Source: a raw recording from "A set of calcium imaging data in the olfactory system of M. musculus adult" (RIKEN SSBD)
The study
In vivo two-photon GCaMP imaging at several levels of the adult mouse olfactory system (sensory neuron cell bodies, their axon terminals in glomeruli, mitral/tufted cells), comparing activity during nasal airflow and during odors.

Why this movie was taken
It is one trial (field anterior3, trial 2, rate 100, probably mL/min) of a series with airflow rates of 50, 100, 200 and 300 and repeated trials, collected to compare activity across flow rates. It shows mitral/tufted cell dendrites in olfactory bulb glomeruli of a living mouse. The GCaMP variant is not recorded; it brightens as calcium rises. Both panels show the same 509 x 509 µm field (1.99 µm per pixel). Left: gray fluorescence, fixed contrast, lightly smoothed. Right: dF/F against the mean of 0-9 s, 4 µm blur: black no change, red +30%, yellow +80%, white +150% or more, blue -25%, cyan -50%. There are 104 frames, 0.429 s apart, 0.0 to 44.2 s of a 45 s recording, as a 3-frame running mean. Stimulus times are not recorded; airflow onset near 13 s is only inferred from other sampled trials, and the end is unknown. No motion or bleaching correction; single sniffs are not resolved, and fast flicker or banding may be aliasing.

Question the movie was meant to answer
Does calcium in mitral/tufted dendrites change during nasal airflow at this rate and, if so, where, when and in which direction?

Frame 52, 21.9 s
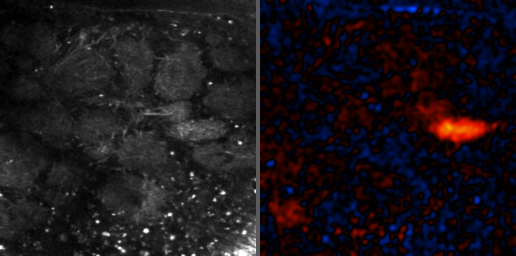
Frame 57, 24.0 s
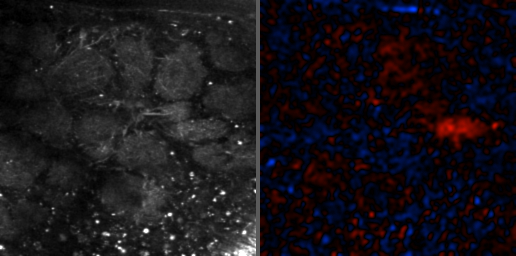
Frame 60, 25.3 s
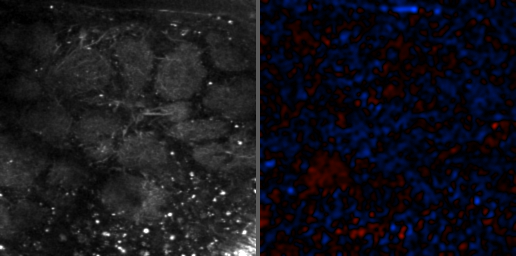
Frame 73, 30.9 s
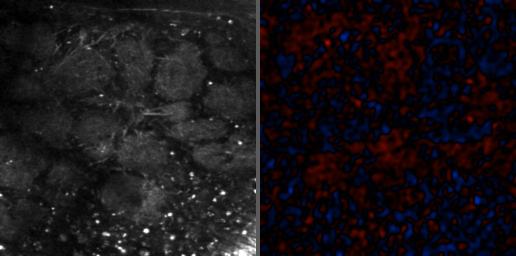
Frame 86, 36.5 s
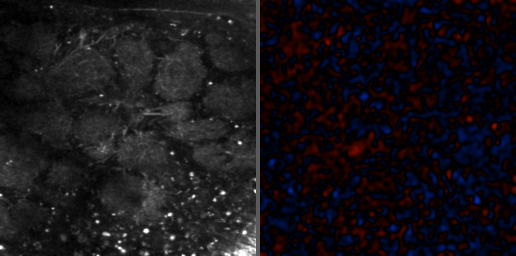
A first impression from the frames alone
A weakly driven glomerulus gains prolonged calcium just as the airflow response ends. Seen: a compact territory becomes faintly raised from about 24.0 s, is clear at 24.9-25.3 s, and stays near +4-6% until about 35.2 s, while the leader falls to flicker. It responded only modestly at the main peak. Inference: release from lateral inhibition, a sensory response to flow offset, or slow late odor delivery could explain an elevation of about 10 s. The compact outline and opposite trend to the leader argue against uniform drift, but the amplitude is close to the size of slow focus changes.

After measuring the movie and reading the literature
One glomerulus brightens late, as nasal airflow ends
In one mouse, a dim smell-relay unit that reacts only weakly while air is blown through the nose rises again for about ten seconds around the time the airflow seems to stop, in all six trials examined, although its neighbours sometimes rise a little too and the cause is unknown.

What could not be tested comes first: there are no stimulus times, no trial without airflow and no second flow duration, so a response to flow offset cannot be separated from an event fixed in trial time.

The first reader saw a faint patch stay raised after the airflow response ended, and worried that it was no bigger than focus drift. The rise is real. The patch is a dim glomerulus about 75 µm across. In the main movie it responds modestly at airflow onset (about +40-55%, against about +250% in the leader), decays to about +4%, climbs to about +11% between 24 and 35 s and returns to baseline. The reader's 4-6% comes from the dF/F panel, compressed by an unsubtracted offset; I recover 5.0% there.

It rises late in 6 of 6 trials, by 11-20%, and is the largest fractional signal among 16 sampled glomeruli in 6 of 6. Masks drawn from the other trials leave 8-20% after local subtraction. Registration changes the values by at most 0.3 points. The 3-frame running mean smears timing by about 0.4 s, so it could not make a 10-s rise. Normalisation does matter: the glomerulus is dim, and in absolute dF other glomeruli rise more in 4 of 6 trials. The rise is therefore not exclusive to it. Four other sampled glomeruli exceed the field median in 6 of 6, by less.

What drives it? The leader falls at 24.0-24.5 s in the five trials at rates 100-300, and many others fall with it at 200 and 300. I infer that flow ends there. The target's steepest rise is at 24.5-26.2 s in 6 of 6. Against this, fitted ramps begin at 20-22 s in three trials, the uncorrected step is only +2 points in 200_1, and in 50_3 all 16 regions step up. An OFF-type response is the best reading, at about 60%.

Release from the leader's lateral inhibition does less well: at rate 50 the leader is at baseline by 18-20 s and the target still rises. Weak responders do tend to rise late while strong ones dip (Spearman -0.61), so a mild circuit component may coexist. Volatiles washed out by the flow and returning when it stops fit as well, untested.

The nearest paper opened, PMC3578271, reports odor-OFF responses in 2% of responding glomerular regions. New here is a repeatable late rise around the end of plain airflow in M/T dendrites, seen in one glomerulus of one animal. The likely source (Iwata et al. 2017) was not accessible, so it may already show this. Cause remains open.

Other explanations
The percentages below overlap: 1 and 2 are mechanisms that could lie within the best reading.

1. Release from lateral inhibition by the leader and other strong glomeruli (about 12%). For: weak responders tend to rise late and strong ones to dip (Spearman -0.61 over 16 hand-placed regions, -0.55 without the target). Against: in 50_3 the leader is at baseline by 18-20 s and no sampled glomerulus is clearly active at 21-23 s, yet the target rises. The target shows no clear suppression below neighbours during flow.

2. Chemical cause (about 35%): volatiles washed out by the flow return when it stops, possibly onto receptor neurons recovered from adaptation. Fits the 1-3 s rise and 10 s decay. Not tested.

3. Clock-locked or global event at about 24 s, such as a valve switch, arousal or a breathing change (about 20%). For: all 16 regions step up in 50_3, and lowmid, topmid and topL are above baseline late in 6/6. Against: the target's fractional rise exceeds the field median by at least 10 points in 6/6. Breathing was not recorded.

4. Focus, motion, haemodynamic, bleaching or normalisation artefact (about 7%). For: the glomerulus is dim, so ratios are enlarged, and it is the absolute-dF maximum in only 2 of 6. Target and structural similarity correlate at 0.28-0.78 after 26 s, though both decline with time. Against: registration changes late values by at most 0.3 points, there is no structural step at 24 s, puncta changes have mixed sign (-5.9 to +7.3%), and the signal mostly returns to baseline (about +5% and +4% after 37 s in 100_4 and 200_1).

5. Random spontaneous event (under 1%): 6/6 repeats at one place and time.

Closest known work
Nearest opened: PMC3578271 (passages opened), two-photon imaging of mouse juxtaglomerular neurons. Calcium rises at odor offset, with latency tracking stimulus duration; 3% of responding cells and 2% of 91 responding glomerular regions were OFF. Same: a rare glomerulus-scale OFF response. Differs: odor rather than airflow, synthetic dyes rather than M/T GCaMP dendrites, and duration was varied there. Left as new here: the late rise around the end of plain airflow, in one glomerulus of one animal.

PMC6397952 (not opened; abstract opening): some M/T cells are selective for odor concentration decrements. Differs: odor, inhalation by inhalation.

PMC3610170 (passages opened): M/T GCaMP2; in awake mice odor offset can look like a response because of sniff bursts. A caution that fits rival 3.

PMC8127944 (passages opened): includes 1 s after the plume in its response window, citing rebound excitation in tufted cells. Differs: odor plume, short rebound.

PMC8059884 (passages opened): glutamate drive to M/T cells can return slowly after odor offset; suppression is mostly inherited from input. Bears on rival 1.

PMC13116878 (passages opened): airflow excites about half of glomeruli; no airflow-off excitation in the passages read.

PMC3027679 (not opened; abstract opening): rat bulb odor response reshaped by nasal flow rate.

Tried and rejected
Fixed ring subtraction: the ring lay partly inside the glomerulus; replaced by leave-one-out masks with a ring further out and a dark-neuropil patch. Bright puncta as focus reporter: noisy, mixed sign, usable only to exclude a consistent step. Single-trial onset fits scatter over 20.1-24.8 s; steepest rise is tighter, 24.5-26.2 s. The claim that the rise is confined to this glomerulus was dropped: four other sampled glomeruli exceed the field median in 6/6, and absolute dF is larger elsewhere in 4/6. The claim that strong glomeruli collapse together in all five trials at 100-300 was narrowed to the two at 200 and 300. Leader release is disfavoured by 50_3. The sixth listed movie (200_2) could not be opened within the limit.

